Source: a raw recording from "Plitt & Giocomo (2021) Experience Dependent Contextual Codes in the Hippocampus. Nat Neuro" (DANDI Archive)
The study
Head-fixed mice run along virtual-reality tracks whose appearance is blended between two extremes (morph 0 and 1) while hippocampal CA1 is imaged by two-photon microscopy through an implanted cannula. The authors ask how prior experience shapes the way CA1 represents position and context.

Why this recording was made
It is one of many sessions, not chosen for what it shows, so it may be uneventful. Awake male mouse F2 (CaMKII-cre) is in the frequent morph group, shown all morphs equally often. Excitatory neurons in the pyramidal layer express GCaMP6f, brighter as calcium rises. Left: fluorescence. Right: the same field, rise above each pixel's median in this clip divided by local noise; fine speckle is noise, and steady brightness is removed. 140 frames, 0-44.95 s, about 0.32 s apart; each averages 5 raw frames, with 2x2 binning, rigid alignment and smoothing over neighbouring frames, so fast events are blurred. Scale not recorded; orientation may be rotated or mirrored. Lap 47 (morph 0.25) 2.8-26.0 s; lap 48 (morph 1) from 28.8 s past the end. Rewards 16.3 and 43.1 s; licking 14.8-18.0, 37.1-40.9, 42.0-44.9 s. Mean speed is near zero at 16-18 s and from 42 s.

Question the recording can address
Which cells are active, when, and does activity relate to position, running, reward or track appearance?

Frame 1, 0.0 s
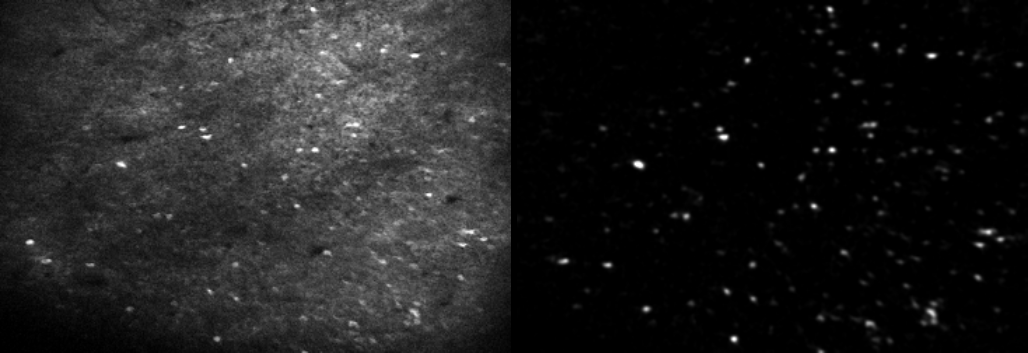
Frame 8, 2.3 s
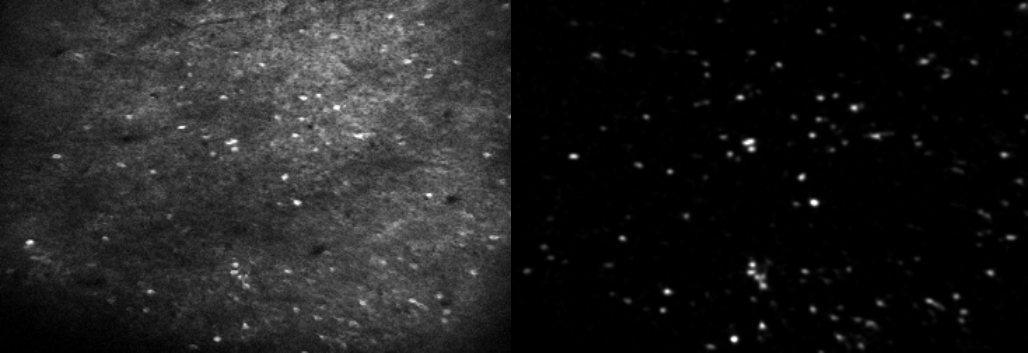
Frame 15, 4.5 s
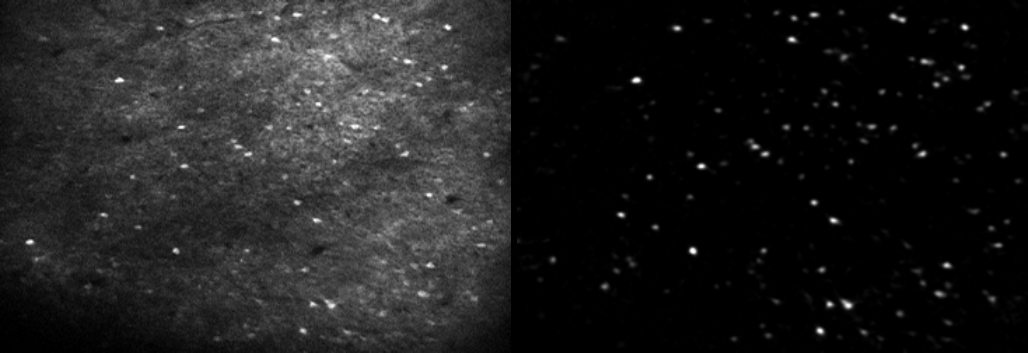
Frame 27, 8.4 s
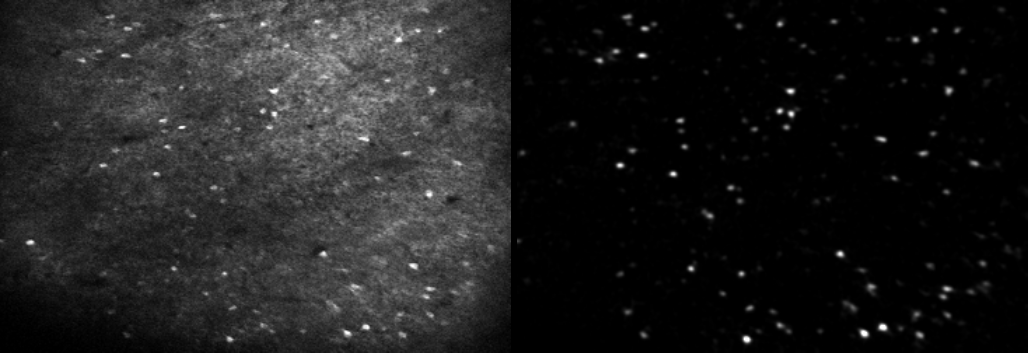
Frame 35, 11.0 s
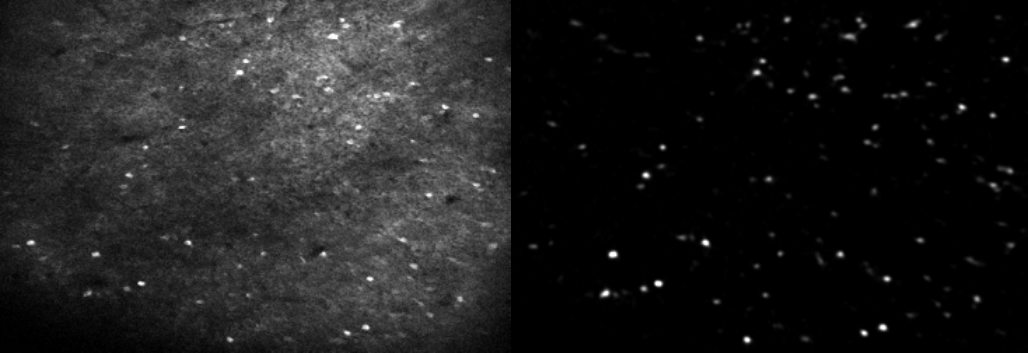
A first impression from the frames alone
The interval between laps brings back part of the same ensemble although the order within laps does not repeat. Seen: the lower-edge soma is strong at 0-2.3 s and again at 26.2-28.1 s, and the notes count about a dozen returning cells, with 26.5 s resembling 0 s more than any other well-separated moment. Of 79 cells shared by the two laps, 15 kept their place against 12 expected by chance. Inference: the end of the track or the passage between laps may be a state that CA1 represents independently of track appearance, while the within-lap code changes with morph or drifts. It could act as a common anchor across contexts. This is one pair of gaps, so the meaning is open.

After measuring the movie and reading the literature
Some of the same cells return between laps
In two intervals between laps on differently decorated virtual tracks, 27 of a mouse's 983 detected hippocampal cells were active both times, more than the 15 expected by chance, while the activity along the laps mostly did not match; known coding of track edges explains this better than a new kind of anchor.

What could not be tested comes first. The question needs many gaps between laps, of different lengths and between every pair of track appearances. The main clip holds one pair of gaps, the first cut by the clip start, and the screen shown between laps is not described in what could be read.

Within that limit the observation holds. Ranking pairs of one-second moments at least about 15 s apart, 0.3 s with 26.5 s comes first and the top six all join the two gaps. Of 983 cells, 27 were active in both, against 15.4±3.8 when each cell's trace was shifted at random (p=0.004). Fourteen had no clear event through most of both laps; removing 10-20 cells abolishes the effect. Matched positions on the laps were above chance in 0 of 7 windows, though the first 100 cm showed about half the pattern excess of the gaps.

The main artefact is a repeated change in imaging plane. Several background tests supported it: the gaps were the most similar pair outside active areas, even after removing image-gradient terms. Filtering had spread light from active cells into that background. With mask-aware filtering the gap pair fell to fifth or sixth of 55 behind licking pairs, and 61% of the shared residual in the first case lay in one small block. A field-wide shift is therefore unlikely but not excluded. Averaging and smoothing act over about a second and cannot create a match 26 s apart. Running speed alone does not explain it.

Repetition is limited. Shared cells just after lap end exceed chance in 2 of 5 other movies, R3 and F2's other session, and not in R5 or two F5 sessions. The first two seconds of laps repeat in 4 of 5. In R3, 26 cells run in a repeated order through end, gap and start, with no gap advantage; in F2's other session the gaps match less than the track does.

One 11-second gap separates lap end from the next start. Its early part shares 11 and 12 cells with two other gaps (p 0.047 and 0.08), its late part 1 and 7, neither above chance. That leans towards lap end, marginally.

The best reading, inferred, is coding of track edges. A context-independent anchor is not shown. PMC12229899, which I opened, already reports CA1 fields concentrated at track start and end, examined through a gray teleport zone, with a minority kept across environments. What is left as new is a single gap match in a morph session and the hint from one long gap. The source paper could not be opened.

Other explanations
1. Repeated imaging-plane or motion state in gaps: not fully excluded, about 10%. Against my reading: several background tests ranked the gaps as the most similar pair (a check, 1st of 55; a check, still 1st after removing image-gradient terms, for co-darkening, and >10 px from somata). For my reading: much of this came from the filter spreading active cells into the mask. With mask-aware filtering the gap pair falls to 5th of 55, and with a wider halo to 6th (16th beyond 10 px), while licking pairs lead, so the measure does detect movement; in the first case 61% of the shared residual sits in one of 54 blocks (rows 240-300, columns 360-420). A fixed-mask test also lost it, on only 2-4% of pixels, and a very strict mask (1% of pixels) is too small to rely on. Shared cells lie in all four quadrants and texture stability in gaps is ordinary (0.915, 0.923; others 0.916±0.007).
2. Running state alone: about 5%. Six speed-matched gap pairs average 0.031, 111 other pairs -0.116, maximum -0.007.
3. Chance or few active cells: about 10%. p 0.004, but 10-20 cells carry it and there is one gap pair.
4. Gap-specific, context-independent state: about 10%. In F2's other session gap excess (0.024) is below on-track excess (0.05-0.10), and R3 shows no gap advantage.
5. Same inter-lap scene on the screen: compatible with edge coding, not separable here.

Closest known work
PMC12229899 (Sosa, Plitt & Giocomo 2025; opened in passages). Same: same lab, head-fixed mice, CA1 two-photon imaging, virtual tracks with a variable-length gray teleport zone between laps. It reports that track-relative fields are densest at track start and end, that edges rather than the teleport are the most salient anchors, that 8.4% of place cells stay track-relative across environments, and that reward-relative sequences extend sparsely into the teleport. Differs: reward location moves, tracks are not morphed, analysis is over many trials. Left as new here: only the single-gap match in a morph session, and a marginal hint from one long gap that it follows lap end.
PMC9452297 and PMC12712063 were seen as abstracts only, general relevance.

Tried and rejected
- Plane-shift tests: favourable to the artefact with ordinary filtering, not with mask-aware filtering or a fixed strict mask.
- Beyond 15 px from somata the gap pair ranks 12th of 55.
- Repeated order inside the main gap: none.
- A common lag through the whole lap: 25 peaks against 17.0±3.6 (p 0.019, 80 cells), but the 51 cells first peaking on the track give 8 against 11.0, so it comes from gap cells.
- Gap similarity always the highest: false in F2's other session and R3.
- My earlier count of four repeating movies, from weak peaks in a sliding comparison, is withdrawn; aligned shuffles support two of five.
- Processing: averaging of 5 frames and 1-2-1 smoothing act over about 1 s and cannot make a match 26 s apart. Subtracting the clip median favours cells silent outside the gaps, but the shift null has the same bias. Excerpting matters: the clip start cuts gap 1, and one gap pair was kept from the session.

